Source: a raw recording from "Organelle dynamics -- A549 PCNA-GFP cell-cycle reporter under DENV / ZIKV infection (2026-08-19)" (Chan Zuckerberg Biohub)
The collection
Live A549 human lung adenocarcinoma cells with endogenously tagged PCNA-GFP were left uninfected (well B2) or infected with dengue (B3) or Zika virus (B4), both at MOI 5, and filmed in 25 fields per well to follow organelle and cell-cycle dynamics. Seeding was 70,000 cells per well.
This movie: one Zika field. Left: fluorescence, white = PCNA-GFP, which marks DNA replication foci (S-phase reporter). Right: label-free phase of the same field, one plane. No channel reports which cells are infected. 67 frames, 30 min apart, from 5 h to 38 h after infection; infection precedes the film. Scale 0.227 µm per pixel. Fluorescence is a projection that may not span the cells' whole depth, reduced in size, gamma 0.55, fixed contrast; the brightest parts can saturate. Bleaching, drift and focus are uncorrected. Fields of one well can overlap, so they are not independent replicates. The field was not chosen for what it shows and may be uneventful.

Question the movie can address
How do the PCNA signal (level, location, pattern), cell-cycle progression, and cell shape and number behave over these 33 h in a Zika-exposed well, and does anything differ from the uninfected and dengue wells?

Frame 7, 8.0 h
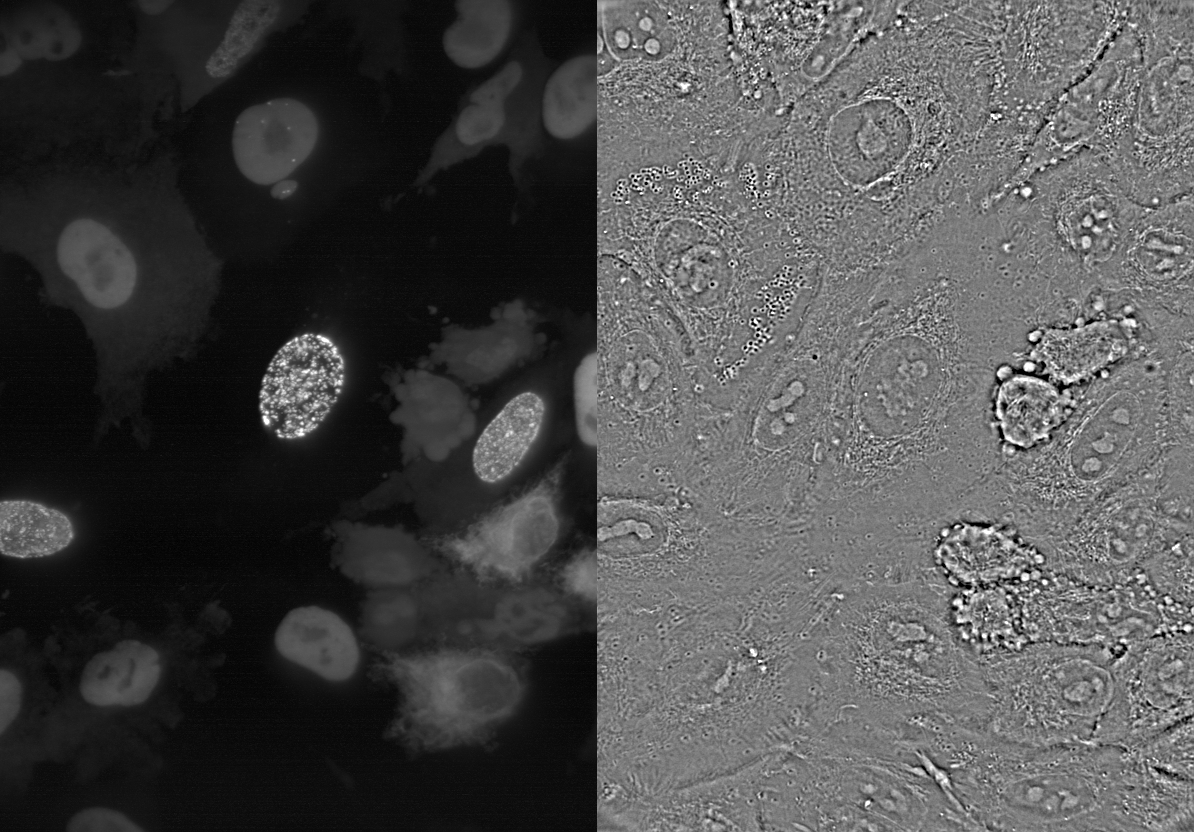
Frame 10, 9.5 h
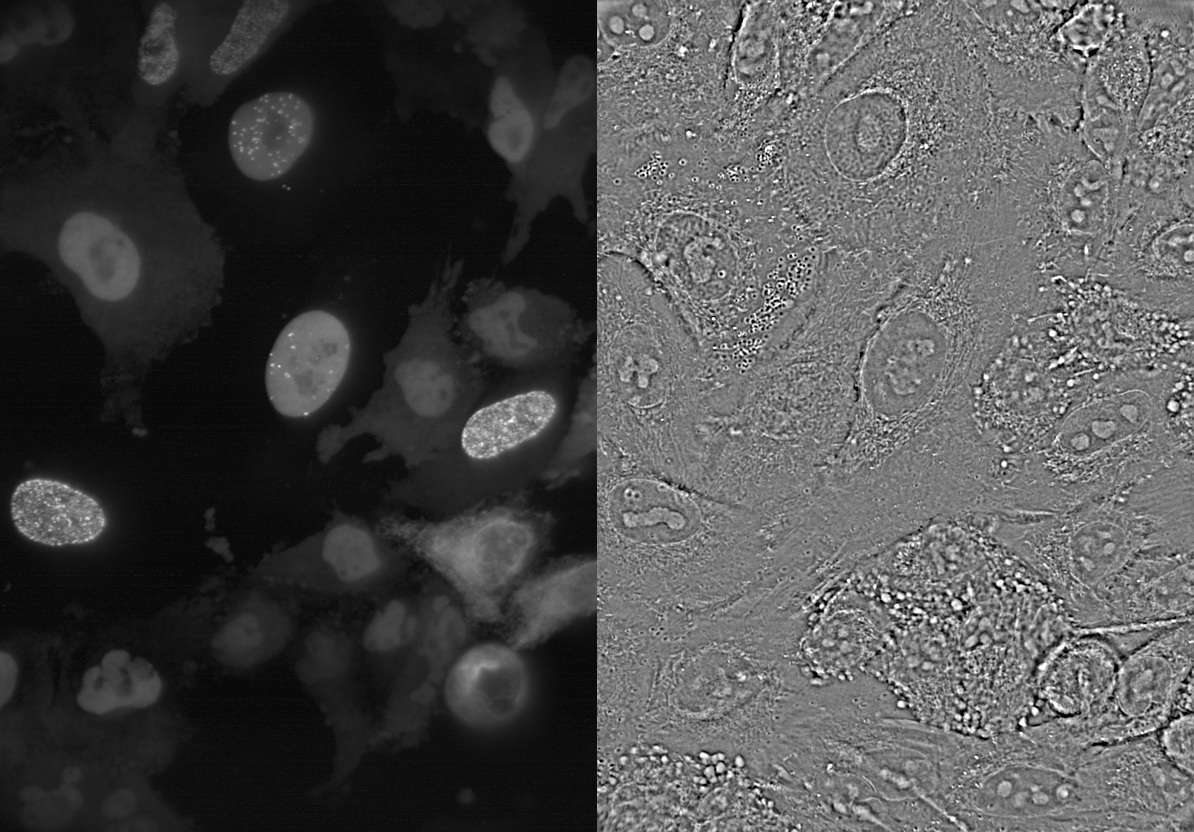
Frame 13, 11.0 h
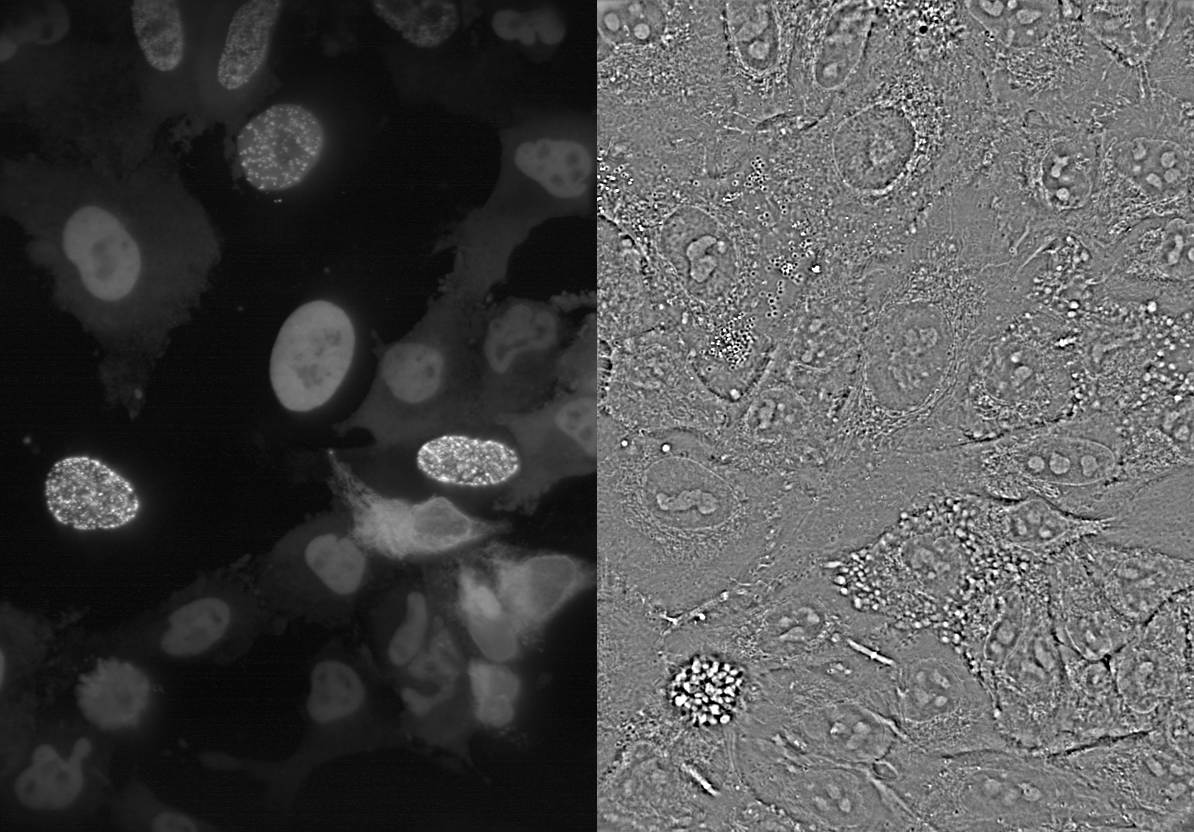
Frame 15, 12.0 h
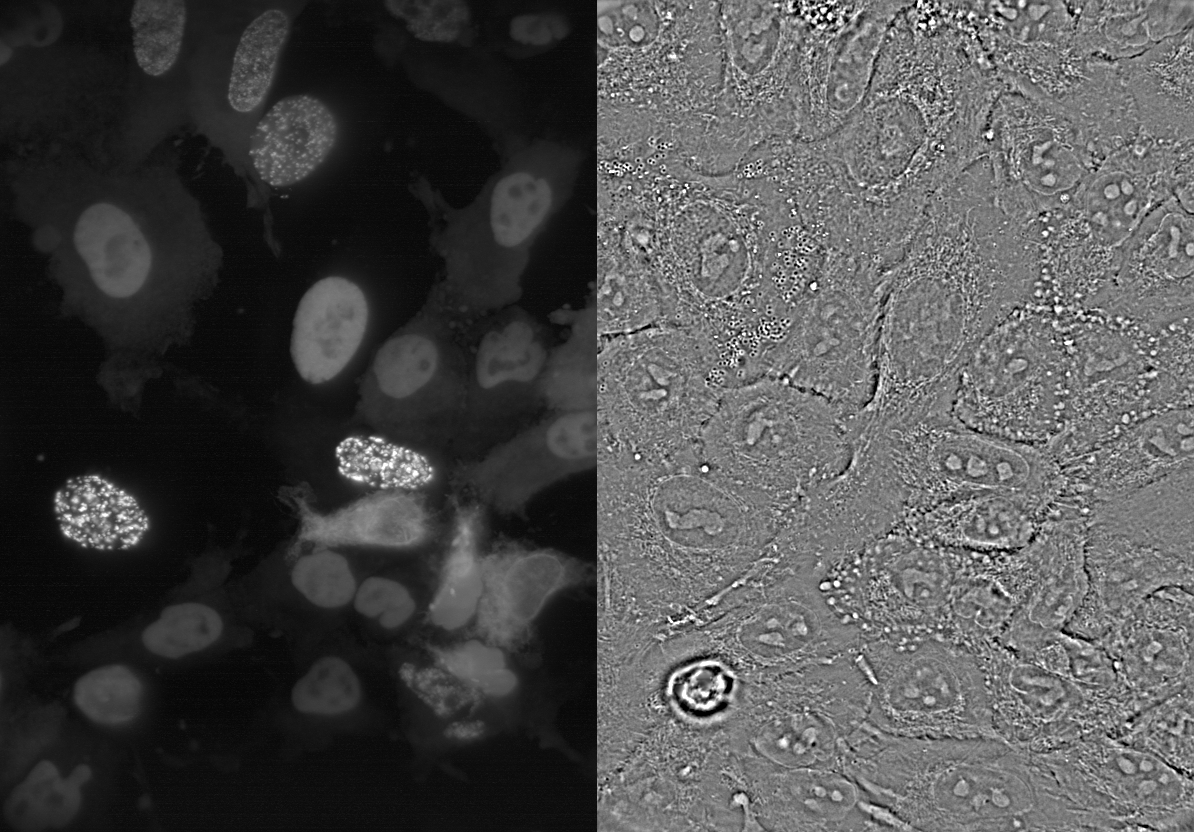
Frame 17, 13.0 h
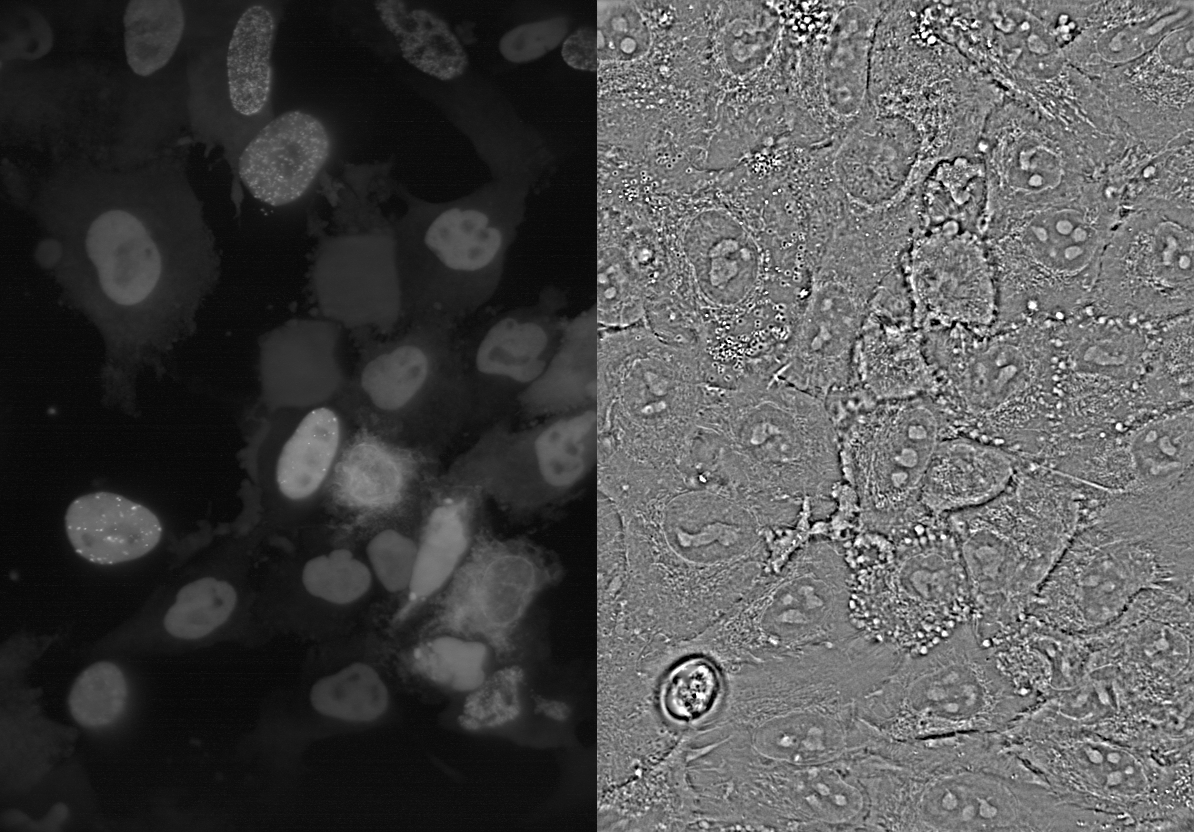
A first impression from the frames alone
Replication foci vanish without a late-S pattern shortly before apoptosis-like death. Frames: the first nucleus kept fine foci for about 20 h, lost most by 28.5 h with no coarse stage, and blebbed by 29.5 h. The second gained foci at about 22 h, lost them from 30.5 h while still fine, and blebbed by 33.5 h. Neighbours that completed S phase all passed through few, large clusters. Established: clamps normally unload after the coarse late stage, and mild replication stress prolongs an early pattern in HeLa (PMC3447815). Inference: replication stalled and the clamps came off before completion. In the second cell the gap between focus loss and death was about 3 h, so unloading is not simply part of cell collapse.

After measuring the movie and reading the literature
Replication foci fade before some infected-well deaths
In 8 of 11 cells seen to die while copying their DNA in Zika and dengue wells, the replication spots faded without reaching the usual final stage 0.5 to 8 hours before the cell collapsed, but too few cells were followed to show that the virus causes this.

The tests that would show replication arrest (EdU, RPA), infection of the dying cells, or separation from apoptosis cannot be run here, and the comparison between infected and uninfected wells is not significant. What follows is an observation with an inferred explanation.

A cell copying its DNA normally ends with a few large PCNA clusters before foci disappear. The first reader saw two nuclei lose fine foci without that stage and then die. Both are real. In nucleus 2 focus area fell from 16% to 3% of the nucleus between frames 51 and 54 while mean PCNA was held, and blebbing came at frame 58; a neighbour's foci sharpened meanwhile. Nucleus 1 held fine foci for about 20 h, against 13-15 h in five uninfected S phases, but its loss ran into collapse within 1-1.5 h and its signal fell 28%.

The event repeats in 2 of 5 other movies: two nuclei in another Zika field and four in the dengue field. Altogether, 8 of 11 recorded S-phase deaths in infected wells lost foci 0.5 h or more beforehand, 6 of them by 2 h or more; 3 of 11 kept foci until the last 0.5-1 h. A third Zika field had no case in 12 exits. Among listed exits, loss then death was 6 of 32 in infected wells and 0 of 12 in uninfected ones (hand-computed one-sided p about 0.13), and one uninfected cell also lost foci without a coarse stage and lived. So the sequence is not universal, not Zika-specific, and not shown to need virus.

In 2 of 8 cases foci partly returned for one or two frames. If real, this is hard to reconcile with finished S phase or bleaching. A change of focus is not fully excluded, because the projection may not span the cell, though nuclear edges and nucleoli stayed sharp.

Hydroxyurea strips PCNA from forks in minutes, with reloading after release (PMC11765805), so the kind of event is known. I put nucleus-wide replication arrest at about 55%; early commitment to death, of which shutdown would be a sign, is the main rival. The first reader's prolonged-early-pattern idea fits nucleus 1 only; nucleus 2 had 8.5 h of S phase.

No paper accompanies the data, and I found no report of PCNA foci fading before death in flavivirus-infected cells. Next: EdU and RPA at focus loss, a caspase inhibitor, an infection marker, z-stacks, and matched death counts in all wells.

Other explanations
1. Early commitment to death: replication is switched off by caspases or energy failure before blebbing. FOR: all 8 cases die; in nucleus 1 and the 0.5 h case, loss and collapse nearly coincide. AGAINST: gaps of 2-7.5 h in 6 cases, partial return in 2. Not separable here from the best reading, and may be its trigger. About 30%.
2. Focus or projection: foci outside the projected depth. FOR: the projection may not span the cell; in the B4_0138 movie the best neighbours also read somewhat higher at f42 (0.21) than f41 (0.15), although these are not matched nuclei, so focus wobble may contribute to the return. AGAINST: edges and nucleoli stay sharp, other nuclei keep foci, loss lasts many frames. About 8%.
3. Normal S completion with the coarse stage missed. AGAINST: the coarse stage is captured in 37 of 48 listed exits; nucleus 2 had 8.5 h of S. About 5%.
4. Bleaching. AGAINST: loss takes 1-3 frames and unevenly between cells. It may contribute to falling means and to the slow uninfected fade. About 2%.
5. Crowding, debris or light stress rather than virus as the cause. FOR: infected-well fields are denser (about 19-38 against 5-22 segmented objects) and contain more dead cells. It is not excluded; it concerns cause and can coexist with the best reading.
6. First reader's prolonged early pattern from mild stress: compatible with nucleus 1 (about 20 h against 13-15 h), not with nucleus 2 (8.5 h).

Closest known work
Nearest, PMC11765805 (opened passages): live HeLa, PC3 and DU145; hydroxyurea removes PCNA foci within minutes and they return after washout. Same: S-phase loss of PCNA foci into the nuclear pool. Differs: drug, no virus; cells recover from hydroxyurea alone. Left as new: spontaneous loss before death in flavivirus-exposed wells, with arrest itself not tested.
PMC3447815 (opened passages): live endogenous PCNA; low hydroxyurea inhibits mid and late S foci. Same: no late pattern. Differs: drug; no loss followed by death in the passages read, which do not establish the first reader's wording.
PMC9093132 (opened passages): Zika in human neural progenitors causes DNA damage and mitotic catastrophe without Chk1/Chk2 activation. Same: Zika and disturbed cycling. Differs: death through mitosis, no live PCNA.
PMC7619400 (abstract): checkpoint loss depletes PCNA/RFC, S does not finish and cells die; no virus.
PMC6914801 (abstract): ATAD5 removes PCNA from stalled forks; no virus.
PMC10653888 (abstract): dengue and Zika trigger eIF2alpha phosphorylation peaking at 24 h; translation arrest only after DENV4.
PMC10754076 (abstract): perinuclear flavivirus replication compartments, possibly like the granular body indenting nucleus 1 (inference).

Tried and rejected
Rejected from the automatic list: main track 66 (frame edge, no death examined), main 191 (frame edge, unresolved), B4_0138 track 177 (cell debris). Main track 58 was flagged as focus loss (dimming below threshold at f43), but foci persist to f44 and it collapses at f45-46, so it counts as foci retained; scoring it the other way would give 9 of 11.
Excerpting: all 67 frames are used and no repeats were flagged. Averaging is not involved. Projection: may not span the cell depth, cannot be tested without z-stacks. Display scaling: gamma was undone; saturation was printed only for the main-movie nuclei.
Tracking is fragmentary (5-10 long tracks per field); most S durations of 0.5-10 h in a check are fragments. Infected-well nuclei with normal S length also exist (main 13 h, B4_0138 12.5 h), so long S is not general. The last call was used before this revision, so nothing further could be measured.

